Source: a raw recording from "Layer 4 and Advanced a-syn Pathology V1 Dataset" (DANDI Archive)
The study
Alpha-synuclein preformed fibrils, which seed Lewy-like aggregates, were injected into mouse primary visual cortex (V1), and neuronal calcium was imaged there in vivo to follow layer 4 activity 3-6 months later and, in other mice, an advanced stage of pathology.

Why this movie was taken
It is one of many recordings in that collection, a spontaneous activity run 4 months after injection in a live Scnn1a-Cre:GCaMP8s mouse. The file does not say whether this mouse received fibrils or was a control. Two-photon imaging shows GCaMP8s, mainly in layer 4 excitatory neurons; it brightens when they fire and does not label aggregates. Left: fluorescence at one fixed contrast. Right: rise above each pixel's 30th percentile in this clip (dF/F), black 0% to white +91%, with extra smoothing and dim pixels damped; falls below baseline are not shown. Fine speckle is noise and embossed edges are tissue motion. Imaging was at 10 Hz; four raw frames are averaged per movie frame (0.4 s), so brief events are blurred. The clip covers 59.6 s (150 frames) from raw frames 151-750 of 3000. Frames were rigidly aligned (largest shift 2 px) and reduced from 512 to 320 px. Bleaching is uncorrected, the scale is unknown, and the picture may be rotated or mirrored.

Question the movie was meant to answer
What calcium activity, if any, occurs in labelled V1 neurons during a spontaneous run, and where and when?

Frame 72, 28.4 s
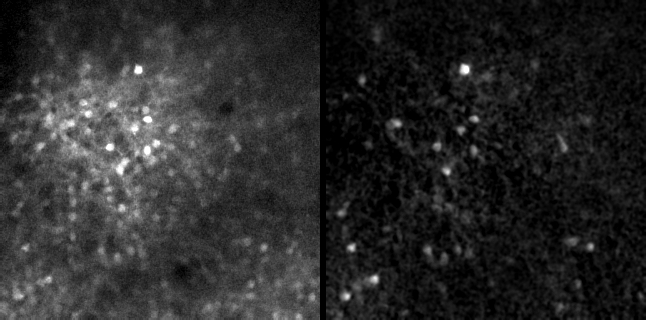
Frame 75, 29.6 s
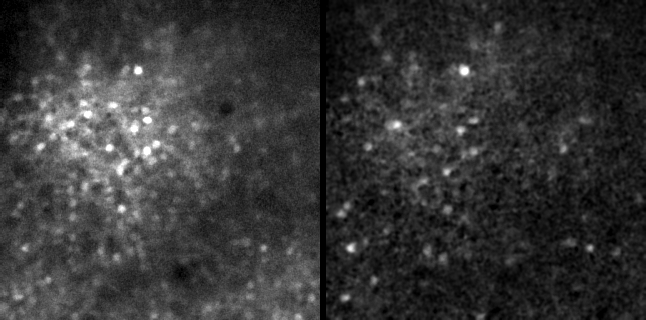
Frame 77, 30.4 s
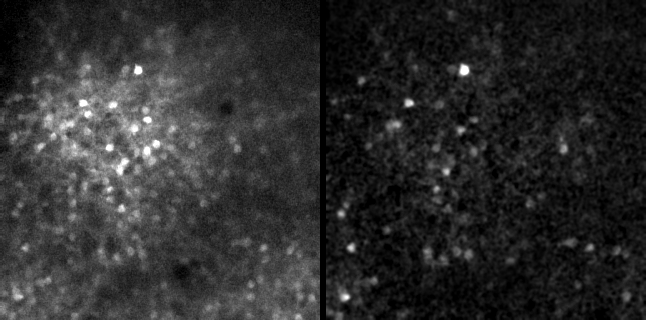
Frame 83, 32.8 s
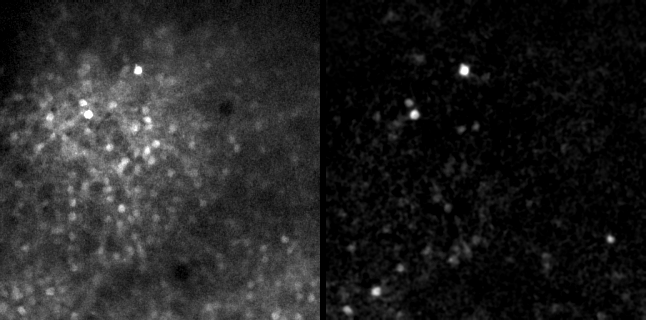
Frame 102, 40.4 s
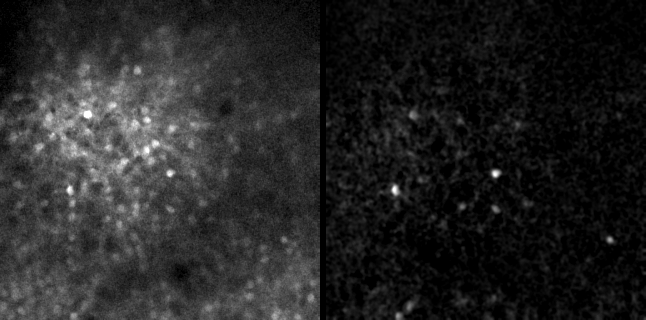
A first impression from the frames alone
A local corner ensemble co-fires and may return in part. Seen: about five neighbours are strong together at 42.4-44.0 s and dim together by 45.6 s, with raised signal between them while the rest of the field stays in register. Apparently the same sites light in part at other times: one or two near 28.4-28.8 s, and at 57.6 s one member saturates while haze returns around its neighbours' positions. Some were also up at 0-5 s. Inference: a recurrent microcircuit, or cells sharing a thalamic afferent group, that is recruited wholly or partly. The late events are about 14-15 s apart, but that is only two intervals and may be chance. Cell identity across events was judged by position only.

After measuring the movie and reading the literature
Five neighbouring cells fire together once, partly again
Five neighbouring brain cells in one corner of the picture brighten together once within about a second, and some of them light up again in other mixes, but one minute of film cannot settle whether they form a group or overlap by chance.

First, what could not be tested. The excerpt is 600 of 3000 raw frames, so repetition in the full run, tuning of these cells and the cause of their joint firing remain untested. The search-corrected co-onset test came out against a special corner (p 0.16-0.82).

In one corner of this V1 field, away from the dense bright patch, 5 of 5 named neurons brighten together once, at about 42 s. After local neuropil is subtracted each rises by 0.58-1.03 dF/F, and half-rise times span 0.7 s. Neighbours G, J and K stay flat and residual shift never exceeds half a pixel, although field brightness and fine contrast rise modestly. Four-frame averaging limits timing to 0.4 s and hides firing order, but cannot create separate somatic peaks; the single plane leaves out-of-focus light possible, especially between touching cells.

Part of the group lights again: 3 of 5 at the start, 2 of 5 at 28 s, 3 of 5 (two weakly) at 57 s; B in none. The first and last are cut by the excerpt. Other corner cells, G, H and E, fire at other times. There is no 15 s rhythm. The joint dimming at 45.6 s is partly a whole-field dip, and the glow between cells is not tied to the group.

Is this reuse more than chance? The evidence is mixed. For: outside the event at least three of five are on in 12 frames against 2.8 expected (p=0.024; 0.014-0.066 across neuropil corrections), and residual correlation exceeds all but one of 25 comparison groups. At 5-40 s it is also above the 99th percentile, though B and D hardly vary then. Against: without the touching cell the frame count gives p=0.057-0.086, correlation is borderline (0.18) and vanishes at 48-60 s (0.03-0.10), and a stronger co-onset occurs elsewhere in the movie. The one other movie of this field does not show the group, but cells could not be matched.

The best reading is an ordinary local co-activation among neighbours with weakly shared drive (inference). Spontaneous V1 groups with stable and transient members are known in layer 2/3 (PMC8376248), and neighbours share tuning over about 40 um (PMC4974656). Only the layer 4 setting is left as new. A fixed microcircuit, a thalamic cause and a fibril effect are not shown; treatment is not stated, and no source paper was found.

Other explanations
1. Recurrent microcircuit or shared-afferent group recruited wholly or partly: 17%. For: tests (a)-(c), and at 5-40 s, before the event, residual r is 0.44 for the five and 0.41 for the four, above the 99th percentile of random local groups (0.25), staying 0.33-0.48 for neuropil factors 0.5-1.2. Against: in that window B and D barely vary (s.d. 0.04-0.06), so r there reflects slow sub-threshold change; B joins 0 of 3 partial returns; raw out-of-event r is -0.05 for B-D and 0.04 for C2-D; at 48-60 s the four give 0.03-0.10; test (d) fails after search. The cause was not tested at all.
2. Chance overlap of active neighbours during slow field-wide changes: 20%, not excluded. For: (d); a stronger unrelated co-onset exists elsewhere in this movie at (119,210), 11.2 s (p=0.0075 in one of eight settings). Against: (a)-(c), 5/11 against 4/105 onsets (post hoc).
3. Motion, focus or display scaling: under 3% for the event; part of the sharp dimming at 45.6 s is a field-wide dip.
4. Neuropil or optical crosstalk: cannot make the somatic peaks (0.5-1.0 against neuropil 0.08) but links touching C1-C2 (and A1-A2), so independent units are about four of the five.
5. Fibril-driven synchrony: untestable; this mouse's injection is not stated.

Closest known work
Nearest: PMC8376248 (passages opened): spontaneous ensembles in mouse visual cortex layer 2/3, found by co-activity against circular-shift surrogates, some stable for weeks and some transient in one session, with flexible membership. Same: spontaneous co-active V1 groups with partial reuse. Differs: layer 2/3, 5-min sessions, tracked cells, no fibrils, not one local corner. What is left as new is only the setting (mainly layer 4, one mouse of unknown treatment), from one full event.
PMC4974656 (passages opened): tuning similarity of mouse V1 pyramidal cells falls with distance (length constant about 38 um), so neighbours may share input. Differs: tuning, not spontaneous events.
PMC5519560 (passages opened): neuropil coherent to at least 200 um and cell-cell correlations weak in layer 2/3; bears on the haze and on neuropil subtraction.
PMC8643497 (passages opened): cortex with fibril pathology has raised spontaneous activity; pairwise correlation unchanged in stationary epochs, raised during whisking. Differs: layer 2/3 of S1, 9 months, striatal seeding.

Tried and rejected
Same-mouse grating run: the field matches (shift 22-26,-52 px; NCC 0.56 overall, 0.65 in the corner), but bright cells there do not clearly sit on the members' positions, so identity was not established. Its strongest local co-onset (18.4 s) is near the mapped corner (14 of 23 cells in the best patch), but 47 of 179 outside also fire and the mapped corner has 8 of 22: a field-wide surge. 16238968 does not match the field (best NCC 0.12). Whole-clip r (0.54; 0 of 5000 shifts as high) was not used as support because it includes the defining event; out-of-event r without regression was 0.37 (shift p=0.0008), or 0.30 for four non-touching cells (p=0.014), and fell to 0.26 and 0.18 when common and slow signals were removed. Positive control: the co-onset test flags 16238777 and 16238963.

